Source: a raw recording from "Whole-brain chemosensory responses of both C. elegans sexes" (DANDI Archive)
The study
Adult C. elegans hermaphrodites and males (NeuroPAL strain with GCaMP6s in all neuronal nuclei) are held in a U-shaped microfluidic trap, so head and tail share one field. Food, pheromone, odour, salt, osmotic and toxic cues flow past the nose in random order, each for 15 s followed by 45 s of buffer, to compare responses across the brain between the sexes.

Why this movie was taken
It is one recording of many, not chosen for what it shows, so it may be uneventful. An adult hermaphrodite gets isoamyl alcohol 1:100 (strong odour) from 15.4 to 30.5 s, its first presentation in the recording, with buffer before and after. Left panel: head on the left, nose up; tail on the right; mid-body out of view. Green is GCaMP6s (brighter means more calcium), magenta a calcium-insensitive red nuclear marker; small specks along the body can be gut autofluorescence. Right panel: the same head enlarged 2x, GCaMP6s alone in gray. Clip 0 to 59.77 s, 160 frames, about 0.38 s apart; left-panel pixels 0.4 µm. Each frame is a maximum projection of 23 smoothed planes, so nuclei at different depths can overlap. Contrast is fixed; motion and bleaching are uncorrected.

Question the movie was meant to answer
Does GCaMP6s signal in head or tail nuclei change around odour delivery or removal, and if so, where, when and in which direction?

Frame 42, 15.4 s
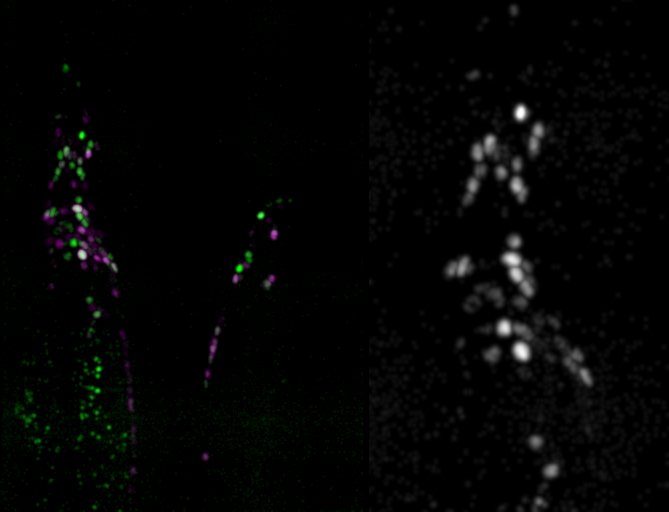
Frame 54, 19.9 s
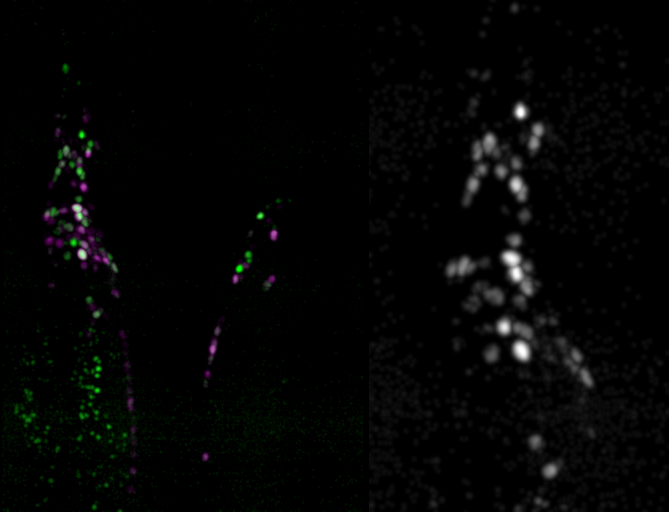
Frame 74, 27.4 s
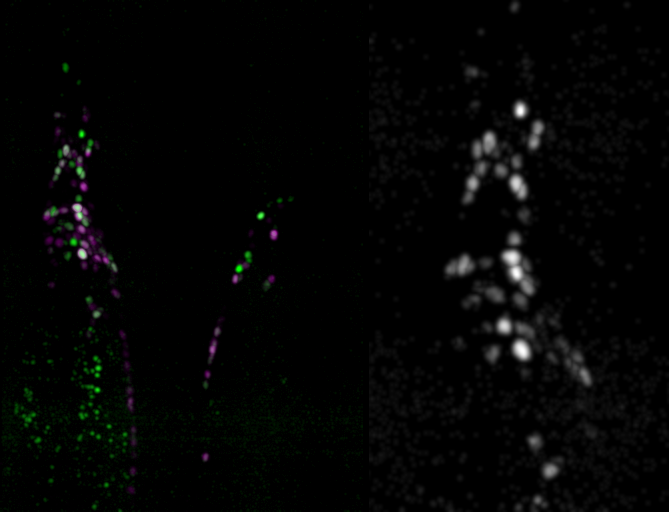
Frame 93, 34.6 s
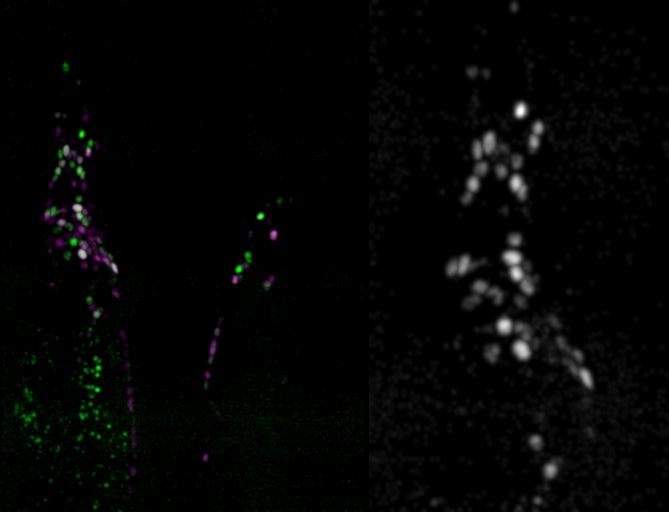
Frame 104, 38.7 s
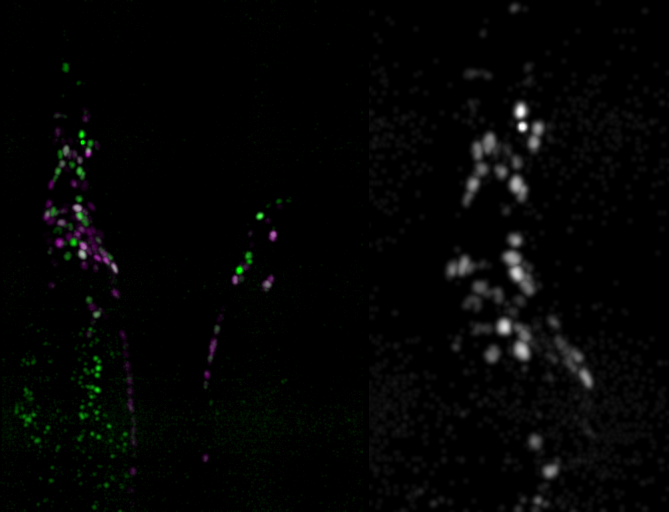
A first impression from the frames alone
A neuron ahead of the nerve ring reports odour presence with a near-square, non-adapting response. Seen: the nucleus is near background before delivery, rises from about 16.5 s, holds a plateau to removal, starts to fall at about 31.2 s and is nearly gone by 34.6 s. Two neurons behind the ring adapt during the same pulse. It ignores the two motor-state switches, so it is cleanly stimulus-locked. Established: amphid sensory nuclei lie behind the ring, but the anterior ganglion holds other sensory classes with endings at the nose (for example BAG, CEPV, IL, URY). Inference: it may be a non-amphid primary sensor of this alcohol, or of a fluid property changed by the valve, and not only a cell driven by amphid neurons as the notes suggest.

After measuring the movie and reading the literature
Front-of-brain neuron tracks strong odour, but adapts
In both of the two worms available that were given a strong alcohol odour, one nucleus just in front of the main nerve ring lights up about a second after the odour arrives, fades somewhat while it lasts and switches off when it leaves; which neuron it is, and whether it senses the odour itself, was not tested.

What cannot be tested comes first. These clips hold no NeuroPAL colours, depth, buffer-only switch, repeat pulse or mutant, so neither the cell's identity nor direct sensing can be decided.

What is seen is solid but small in number. In 2 of 2 hermaphrodites given strong isoamyl alcohol, one nucleus in the gap ahead of the nerve ring steps up about a second after delivery and returns to baseline after removal. The change is 8.9-fold and 12.5-fold in magenta, in 1 of 14 and 1 of 13 anterior nuclei. It stays flat in the first worm while other nuclei switch state. In four other movies, 0 of 58 anterior nuclear peaks changes more than 3.1-fold. Smaller odour-timed changes do occur there, a second odour-locked nucleus exists in the main worm, and I could not match cells across worms, so absence at low dose or for other cues is only suggestive.

Two parts of the first description fail. The response adapts: green falls 26% and 16% within the pulse in the two worms, while most neighbouring nuclei stay near 1.0; unclipped magenta pixels fall only 11% in each, so the size is uncertain. The flat magenta top is a display clip. And the 'calcium-insensitive' magenta channel carries more change over time than green in 6 of 6 movies, which suggests that channels are swapped or mislabelled; uneven green/magenta slopes show that simple bleed-through is not the whole account.

Could processing have made this? Maximum projection can overlay a left/right pair or nuclei at other depths, so 'single' is unproven. Fixed contrast, gamma and clipping made it look squarer and nearly absent at rest. The excerpt holds one presentation. None of these makes an odour-timed step in one nucleus in two worms; motion is under two pixels.

The best inference is an anterior sensory neuron, BAG most likely. The nearest opened paper, PMC13690342, reports BAG as a strong ON neuron to 1-octanol. BAG also peaks and then holds a plateau to CO2, though over about 30 s, slower than here (PMC3115024). ASH and AWA respond to 1% isoamyl alcohol (PMC8600271), so a forward-lying amphid cell, an amphid-driven neuron, or a gas or pH change in the strong solution all remain open.

What is left as new is the odorant and a time course without a name. The source paper was not readable and very probably plots it. I call it a real, ordinary, new case of a known kind.

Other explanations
1. Another anterior sensory class (CEPV, URY, IL, OLQ/OLL), about 0.15: position fits; not excluded.
2. Amphid neuron lying forward (for example ASH or AWA), about 0.12: both are activated by 1% isoamyl alcohol (PMC8600271); the same forward position in 2 of 2 worms weighs against displacement but not against a normal forward-lying cell.
3. Ring interneuron or motor neuron driven by amphids, about 0.13: onset within about 1 s and motor-state independence do not exclude it.
4. Valve, pressure or flow switch alone, 0.05: valve switches to weak odour, salt or ascr#3 evoke no equal step (0 of 4 movies), but no buffer-to-buffer switch was available.
5. Motion, focus or hot pixels, below 0.02: motion under 2 px, neighbours do not share the step; the white spots at 38.7 and 41 s last single frames and lie elsewhere.

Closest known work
Nearest: PMC13690342 (opened). Same: NeuroPAL whole-network GCaMP, microfluidic pulses, an alcohol that can repel, a non-amphid ON neuron (BAG) beside ASH. Differs: 1-octanol, 30 s pulses, named cells. Left as new: only the odorant, and the forward nucleus's time course in two worms, without identity.
PMC3115024 (opened): BAG peak then plateau to CO2, with unc-13/unc-31 tests. Differs: cue and slower peak.
PMC8600271 (opened): 1% isoamyl alcohol activates ASH and AWA; amphid neurons only in the passages read.
PMC13661047 (opened): no mention of BAG or URX.
Lin et al. 2023: cited in PMC13690342, not opened.

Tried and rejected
Non-adapting plateau: rejected in 2 of 2 worms (clip). Motion or focus: rejected. Bleaching as cause of the decline: rejected, neighbours near 1.0, with exceptions (main 0.77 and h6 0.84 are probably this nucleus itself; h6 1.55 is unexplained). Green as the only calcium channel: rejected. L/R partner from blob shape: not resolved. A second odour-locked anterior nucleus at main (79,165), 3.1-fold, so the cell is not the only anterior responder. Not runnable: identity, depth, buffer-only switch, later presentations, mutants.

